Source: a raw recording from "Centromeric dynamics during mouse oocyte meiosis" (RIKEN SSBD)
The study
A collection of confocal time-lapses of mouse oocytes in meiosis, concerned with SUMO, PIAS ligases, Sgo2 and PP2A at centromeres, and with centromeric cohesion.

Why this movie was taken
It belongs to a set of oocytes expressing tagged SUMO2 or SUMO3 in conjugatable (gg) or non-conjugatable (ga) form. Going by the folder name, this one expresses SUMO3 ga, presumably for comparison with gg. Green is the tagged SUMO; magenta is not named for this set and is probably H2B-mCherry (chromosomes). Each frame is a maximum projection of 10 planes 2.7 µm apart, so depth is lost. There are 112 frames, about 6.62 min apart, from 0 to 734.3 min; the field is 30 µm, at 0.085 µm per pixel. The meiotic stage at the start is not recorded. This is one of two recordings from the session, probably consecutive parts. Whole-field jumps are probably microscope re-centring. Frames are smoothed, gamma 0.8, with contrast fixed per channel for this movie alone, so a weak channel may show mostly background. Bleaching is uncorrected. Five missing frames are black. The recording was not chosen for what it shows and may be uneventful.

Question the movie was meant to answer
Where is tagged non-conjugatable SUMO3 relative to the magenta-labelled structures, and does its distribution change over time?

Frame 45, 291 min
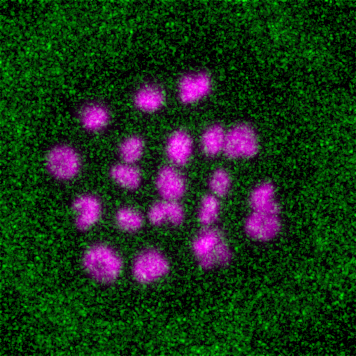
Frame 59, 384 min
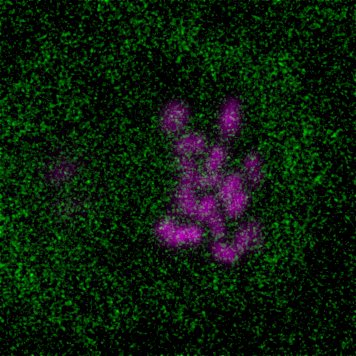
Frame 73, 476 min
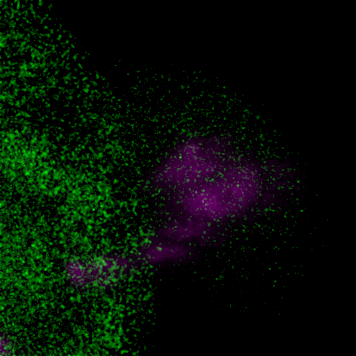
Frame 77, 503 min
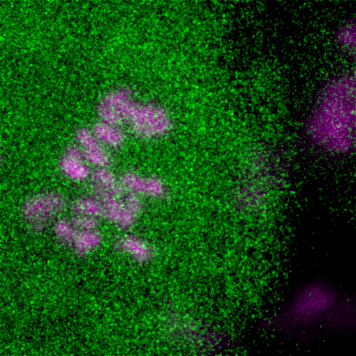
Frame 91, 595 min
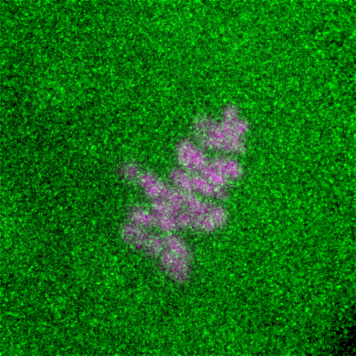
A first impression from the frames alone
One anaphase set splits again, roughly at right angles to the first separation. At 377 min the two groups separate across the field. At 397 min the band still in view has a detached row at its lower end, and by 417 min the centres of the two parts have moved from about 10 to 16 µm apart along the band's length. Two chromatin masses still lie outside the oocyte at 503 min, again about 16 µm apart, so the split may have persisted. A single anaphase pole should keep its set together. A splayed or extra acentrosomal pole, a polar body furrowing through its own chromatin, or a ring of chromosomes pressed against the cortex and seen from above could each produce this. The oocyte's own set stayed together. That the 503 min masses are the same two parts is inference.

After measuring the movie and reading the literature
A polar-body chromosome set breaks apart after anaphase
In one mouse egg cell, in projected images, the chromosomes bound for the first polar body did not stay together: a row holding about a quarter of their visible signal moved sideways, from 8 to 18 µm from the rest, over about 33 minutes, for an unknown reason.

Several tests this claim needs could not be run: the separate planes, spindle and membrane markers, and a polar body set followed for the same time in another oocyte. The finding rests on 1 of 1 oocyte, seen in projection.

At the end of meiosis I a mouse oocyte parts its chromosomes into two equal sets, one of which leaves in the first polar body. Published imaging has each set packed into a dense cluster about 25 minutes after anaphase starts (PMC6168559). Here the first separation is nearly even, 45% against 55% of the signal. The set followed afterwards then stretches instead of packing. Its bottom row moves off roughly at right angles to the first separation, from 8.4 to 18.3 µm between centres over frames 60-65 (33 minutes), and the gap grows from 0.4 to 6.7 µm. The row has 26-29% of the set's signal, so this is not a second equal division.

Could the projection have produced it? A pure tilt would need about 25 µm hidden in a 27 µm stack (inference); some tilt is possible. A curved set whose middle left the planes should lose signal as the gap opens. Over frames 62-65 it does not. Three measurements weaken this: the signal fell by about half between frames 58 and 62, the gap is slightly brighter than the background beside it, and about three quarters of red pixels are clipped to zero, so a faint link would not show. Repeated frames and saturation are excluded.

Afterwards the picture is more complex than two parts. Small pieces appear over the oocyte margin, and a strand runs from the main mass to it. At frames 76-77 two masses lie outside the oocyte and two over its rim. The lower outer mass is much smaller than the row was, and the row was out of view in between, so persistence is not shown. Low green in that mass at frame 77 hints at a separate compartment, but frame 76 gives no clean support. The oocyte's own set was loose too.

The best reading is a disordered telophase I, with stray chromatin left as the polar body formed. The cause is untested. The two other oocytes that reach anaphase are not usable as negatives: their polar body sets are soon cropped, and some late cropped views show gaps. Nothing here ties the event to SUMO3 ga.

Aberrant anaphase I and fragmented polar bodies are known. What remains is the timed geometry of one case. The source paper was not accessible.

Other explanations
1. Projection: tilt of a set that was already extended in depth (about 13%). 15 to 29 µm would need about 25 µm hidden in the 27 µm stack at f58 (inference). A partial contribution from tilt is quite possible.
2. Continuous curved set whose middle left the planes or fell below the clipped floor (about 12%). Against: over f62-65 signal is flat while the gap grows 1.6 to 6.7 µm. For: signal fell before f62, gap is slightly above side background, black is clipped.
3. Splayed or extra acentrosomal pole (about 12%). Gives a discrete row with its own direction. The set was one group at f58; no spindle marker, so untested.
4. Ordinary fragmentation of a formed polar body (about 8%). Split starts about 13-20 min after anaphase is seen, before a dome is recognisable.
Not separate percentages: phototoxicity or poor oocyte health may underlie any of these. A SUMO3 ga effect is untested: 1 oocyte, no other SUMO3 ga movie opened reaches anaphase.
Checked artefacts: no identical or black frames and no saturated red pixels in f57-79; field shifts cannot alter within-frame distances.

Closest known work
Nearest opened: PMC6168559 (passages; Wei 2018, mouse oocytes, 5-min intervals). Same: live anaphase I; anaphase lasts 25.4 min and ends with dense clusters at poles, and 15% of Mos-depleted oocytes (16 of 108 as printed) extruded a second polar body. Differs: passages read do not describe one set parting sideways.
PMC3179692 (opened from offset 3000; Wang 2011). DNA beads near the cortex induce a cap, and bead spindles near the cortex a furrow. Differs: meiosis II, beads.
PMC7253481 (passages; Yoshida 2020). Aberrant anaphase I in Ndc80-deleted mouse oocytes. Differs: deletion, earlier spindle failure.
PMC9530936 (passages). Fragmented polar bodies are a routine class; the first may divide further. Differs: human, shape only.
Left as new: the timed geometry of one case. The literature search covered open papers only.

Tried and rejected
Second division: rejected as a description, since the row has 26-29% of signal, not half. Counting chromosomes at f58: objects overlap. SUMO on stray pieces: mixed (54 vs ring 39 at f70; 56 vs 40 at f74; 66 vs 73 at f76), no claim. Linking the row to the late lower mass: row out of view. Control splitting: cropped sets, inconclusive. Corrected from my first version: signal was not constant over the whole event (only f62-65), the gap is not strictly black, and the control sets cannot serve as a negative.

